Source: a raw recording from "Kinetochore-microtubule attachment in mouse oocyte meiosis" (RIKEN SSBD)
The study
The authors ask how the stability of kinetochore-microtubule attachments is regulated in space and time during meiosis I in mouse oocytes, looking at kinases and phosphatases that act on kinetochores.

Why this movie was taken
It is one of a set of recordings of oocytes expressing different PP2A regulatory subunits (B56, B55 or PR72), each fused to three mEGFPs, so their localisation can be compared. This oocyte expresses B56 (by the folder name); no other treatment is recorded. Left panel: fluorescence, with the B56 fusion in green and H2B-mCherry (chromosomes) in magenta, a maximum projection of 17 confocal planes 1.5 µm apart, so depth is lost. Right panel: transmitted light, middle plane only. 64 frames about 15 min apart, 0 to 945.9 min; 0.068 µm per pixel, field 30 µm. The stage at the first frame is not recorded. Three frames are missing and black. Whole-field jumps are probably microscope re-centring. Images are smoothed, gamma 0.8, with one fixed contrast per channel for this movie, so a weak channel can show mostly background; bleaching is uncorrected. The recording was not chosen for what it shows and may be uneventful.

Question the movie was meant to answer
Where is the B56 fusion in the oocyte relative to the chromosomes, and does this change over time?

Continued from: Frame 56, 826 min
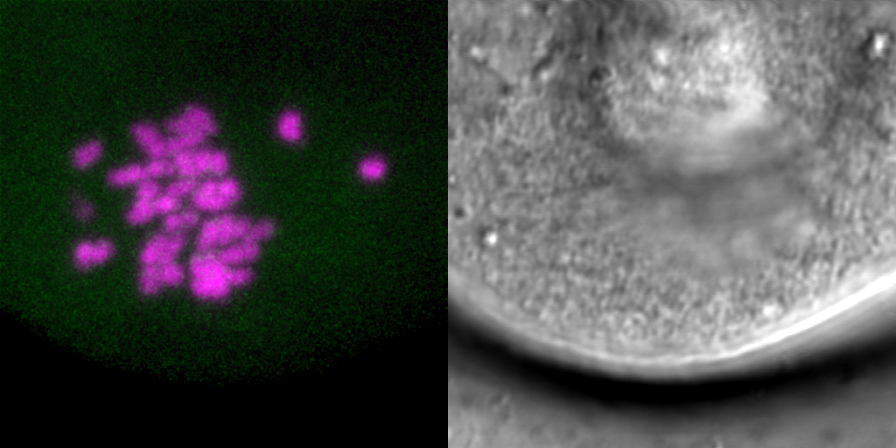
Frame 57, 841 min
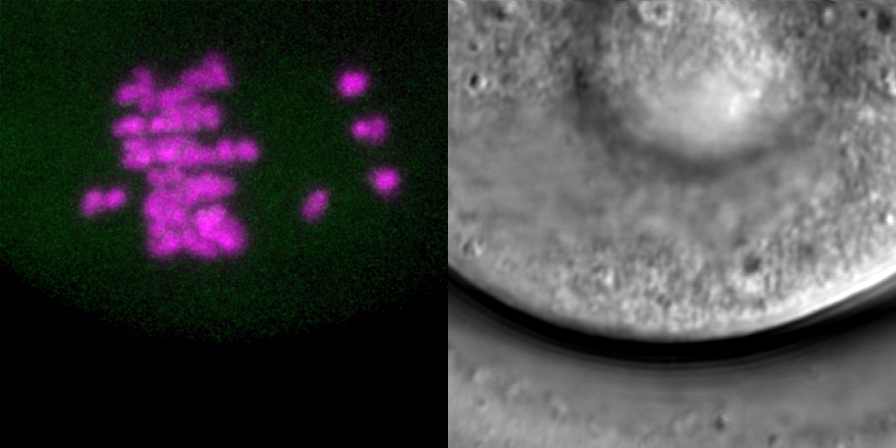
The egg's dyads are lining up more regularly across the meiosis II spindle, but a few still lie off the plate. The oblique bodies of 826 min give way to a straighter band about 13 µm long and mostly 7–8 µm wide. Within it, chromosomes form parallel rows pointing across the band, as expected when sister kinetochores are pulled toward opposite poles; a side-on turn could sharpen this pattern. The inferred spindle axis runs nearly parallel to the nearby cortex, as is typical of mouse meiosis II. Band and cortex shift together, so the spindle itself has not clearly moved.

One two-lobed body now flanks one side and four flank the other, compared with three and two before, still spanning about 19 µm. Some may have joined the band or changed sides, but tilting or entry into the imaged volume is equally possible.

B56 coats the dyads, strongest toward the middle of the band, with brighter spots or short streaks along some rows. The off-plate bodies carry it too, so recruitment does not wait for alignment. Centromeres and kinetochores are unlabelled, so either could hold the brighter pool.

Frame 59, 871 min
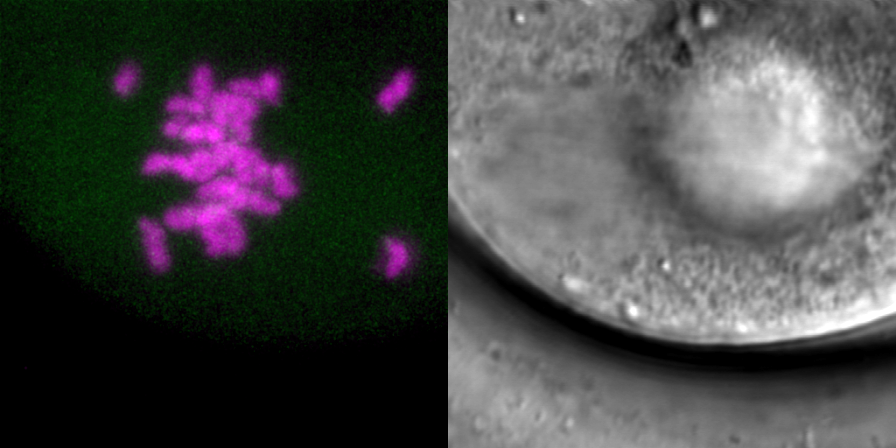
The egg still has not settled into a stable metaphase II plate, and the regular alignment of 841 min proves short-lived. The parallel rows loosen by 856 min, and by 871 min the band is ragged and bent, about 13 µm long and up to 10 µm wide. Many dyads still lie roughly across it, so opposing pulls probably persist. The cortex and chromosomes also shift, so part of the disorder may be rotation.

Bodies on the flank away from the near cortex drop from four to three to two. Across the band, one body becomes two, including a rod lying alongside the band rather than along the inferred spindle axis, as expected for a dyad without balanced tension. Chromosomes may be exchanging between plate and poles while faulty attachments are corrected, but passage through the imaged volume could also explain these changes. The outer bodies remain roughly 20 µm apart, with no sign of anaphase II.

B56 stays on the dyads, with bright streaks in the band, the strongest near one end, and a weaker signal on the off-plate bodies. It does not fade as the rows loosen, so its presence on chromosomes does not itself secure alignment.

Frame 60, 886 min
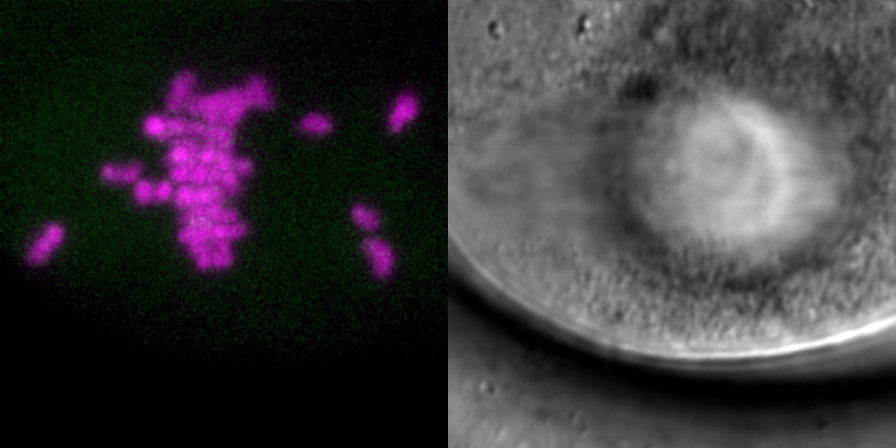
The egg's dyads have drawn back into a tighter band, so the metaphase II spindle is probably still pulling on them from both sides, but alignment remains incomplete. The ragged band of 871 min is now straighter, still about 13 µm long, with a core only 5–6 µm wide. Faint transmitted-light striations run across its line, as expected of spindle fibres. Several two-lobed bodies project from the side nearer the cortex, probably dyads partway onto or off the plate.

The bodies away from that cortex return from two to four, and one two-lobed dyad now lies about 8 µm outside the band on the opposite flank. The outliers span about 24 µm, up from roughly 20 µm. Some may have been pulled poleward by unbalanced attachments, but the changed focus and cortex suggest that tilting or entry into the imaged volume contributes. With the plate intact, this is not anaphase II.

Cytoplasmic B56 is dimmer, but the transmitted light dims too, so this is probably optical. B56 still stands out on the dyads, concentrated along the middle of the band and visible on the isolated bodies.

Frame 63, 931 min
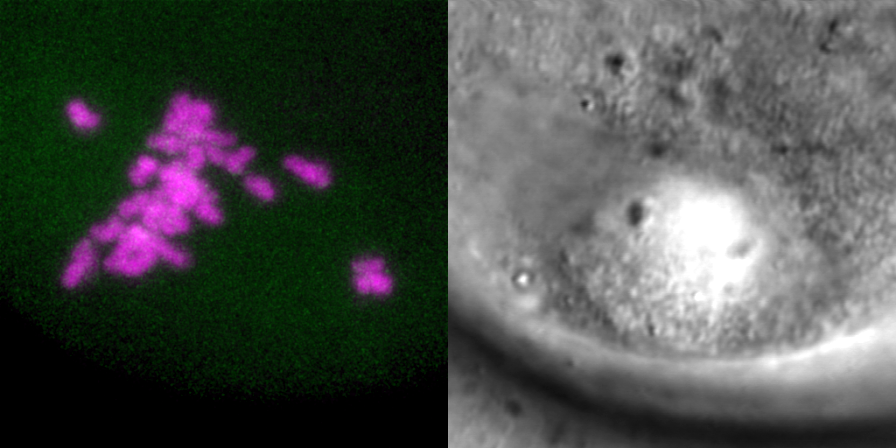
The egg is still holding its dyads in a metaphase II band under opposing pulls, and between 916 and 931 min the spindle probably turns as a unit. At 901 min the band sharpens into about five parallel rows across a core 5–6 µm wide, which loosen at 916 min, so regular alignment again proves brief. By 931 min the band has tilted roughly 30°, and most of its rods and the outliers on both sides swing the same way. This keeps the inferred axis roughly parallel to the nearby cortex; rolling of the whole egg could also do it.

Outliers persist on both flanks, about 23 µm apart along that axis. One is four-lobed, possibly two adjacent dyads. Changing counts may reflect failed congression or passage through the imaged depth. No chromosome sets separate, consistent with metaphase II arrest.

B56 remains on the dyads, brightest in a few spots near the band's midline and also clear on most isolated bodies, and it turns with the band. This fits a stable pool bound to the chromosomes. Cytoplasmic B56 brightens at 931 min with the transmitted light, so that rise is probably optical.

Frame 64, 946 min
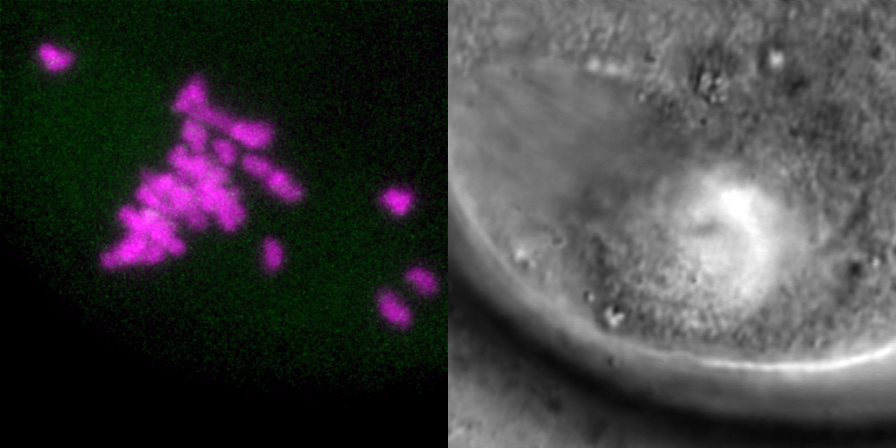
The egg still holds most of its dyads in one meiosis II band, but the unaligned bodies now lie farther out, so congression remains incomplete as the recording ends. The band keeps its tilt and stays about 13 µm long, while its end farthest from the cortex thins into separate bodies. The span between outliers grows from about 23 to 28 µm, mostly because the lone one on one flank recedes from about 7.5 to 12 µm from the band. Unbalanced poleward pulling or spindle lengthening could do this, as could tilting. The four-lobed body is probably now two bodies about 2.5 µm apart, favouring adjacent dyads, though tracking across 15 min is uncertain. With the band undivided, this is not anaphase II.

B56 coats the dyads, with its brightest spots inside the band, and also marks the receding outlier, so losing alignment does not strip it from chromosomes. Across the movie B56 was thus found in three places: faint points on aligning bivalents in meiosis I, the midbody, and the egg's meiosis II chromosomes. Whether the chromosomal pools sit at kinetochores, centromeres or more widely is not resolved.

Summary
Meiosis I separates homologous chromosomes on a spindle whose kinetochore attachments are corrected by Aurora kinases and, from other work, stabilised by PP2A-B56. At 0 min the oocyte's bivalents form one condensed mass, probably in early prometaphase I. By 60–165 min they spread into a belt-like ring, probably on the surface of a growing microtubule mass. From about 195 min bivalents stretch along a shared axis, indicating a bipolar spindle, and most congress by 270–330 min while faint B56 points appear on them. Homologues separate between 330 and 345 min, and a furrow cuts off the first polar body by 360 min. The chromosomes stay condensed without a visible nucleus, as expected when meiosis II follows directly. B56 marks the midbody until it leaves view around 706 min, while rolling of the cells complicates tracking. From about 676 min B56 also coats the presumed egg dyads, which gather by 736 min into a meiosis II band that repeatedly tightens and loosens. Several bodies remain off it at 946 min, with no anaphase II.

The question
Yes, in part: B56 changes place with the stage of meiosis. At 0–180 min it is diffuse, slightly stronger in the granule-free zone around the bivalents, with no points on them. Faint points appear on bivalents at 240–270 min, are clearest at 285–330 min, mostly toward bivalent ends, and largely vanish by 345 min. B56 then concentrates at the furrow by 360 min and forms a midbody ring; chromatin overlapping that ring is best explained by projection. In meiosis II it coats the egg's dyads, faintly from about 676 min and strongly at 826–946 min, with brighter spots near the band's midline. Polar-body chromosomes with similar H2B brightness show none, so this is not leakage between channels. The chromosomal signals are weak beside the midbody and hard to see under H2B in the overlay. Without a kinetochore or centromere marker their exact site is unresolved. Swings in diffuse B56 follow the transmitted light and are probably optical.

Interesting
B56 persists at the midbody for over five hours, as a ring or disc. It could regulate central-spindle proteins or abscission. The location is fairly certain, its function unknown. Co-imaging tubulin and KIF4A, staining endogenous B56 and testing a binding-deficient B56 mutant would help.

B56 accumulates on the egg's meiosis II chromosomes but not on the polar body's, although both came from the same division. The difference is clear, its cause unknown. In other cells CDK1 promotes B56 recruitment to chromosomes through RepoMan (PMC4703885), and Sgo2 recruits it to oocyte centromeres (PMC7072534), so lower CDK1 activity or less Sgo2 in the polar body are guesses. Staining Sgo2, BubR1 and a CDK1 target in both cells would test them.

At least one bivalent still lies off the plate at 330 min, 15 min before separation is seen. The oocyte may enter anaphase with an unaligned bivalent, but it could have congressed between frames. Confidence is low to moderate. Imaging every 1–2 min with kinetochore and MAD2 markers, then counting chromosomes in the egg, would test this.

Bodies remain outside the meiosis II band from 736 to 946 min. Most carry B56 like the band, so they are probably egg dyads with faulty attachments or separated chromatids, not stray polar-body chromosomes. Another oocyte expressing the same fusion forms a compact meiosis II plate, so B56 expression does not always cause this. Centromere labelling would count sister kinetochores, cold-stable microtubules would reveal attachments, and oocytes expressing only H2B-mCherry would test whether B56 overexpression contributes.

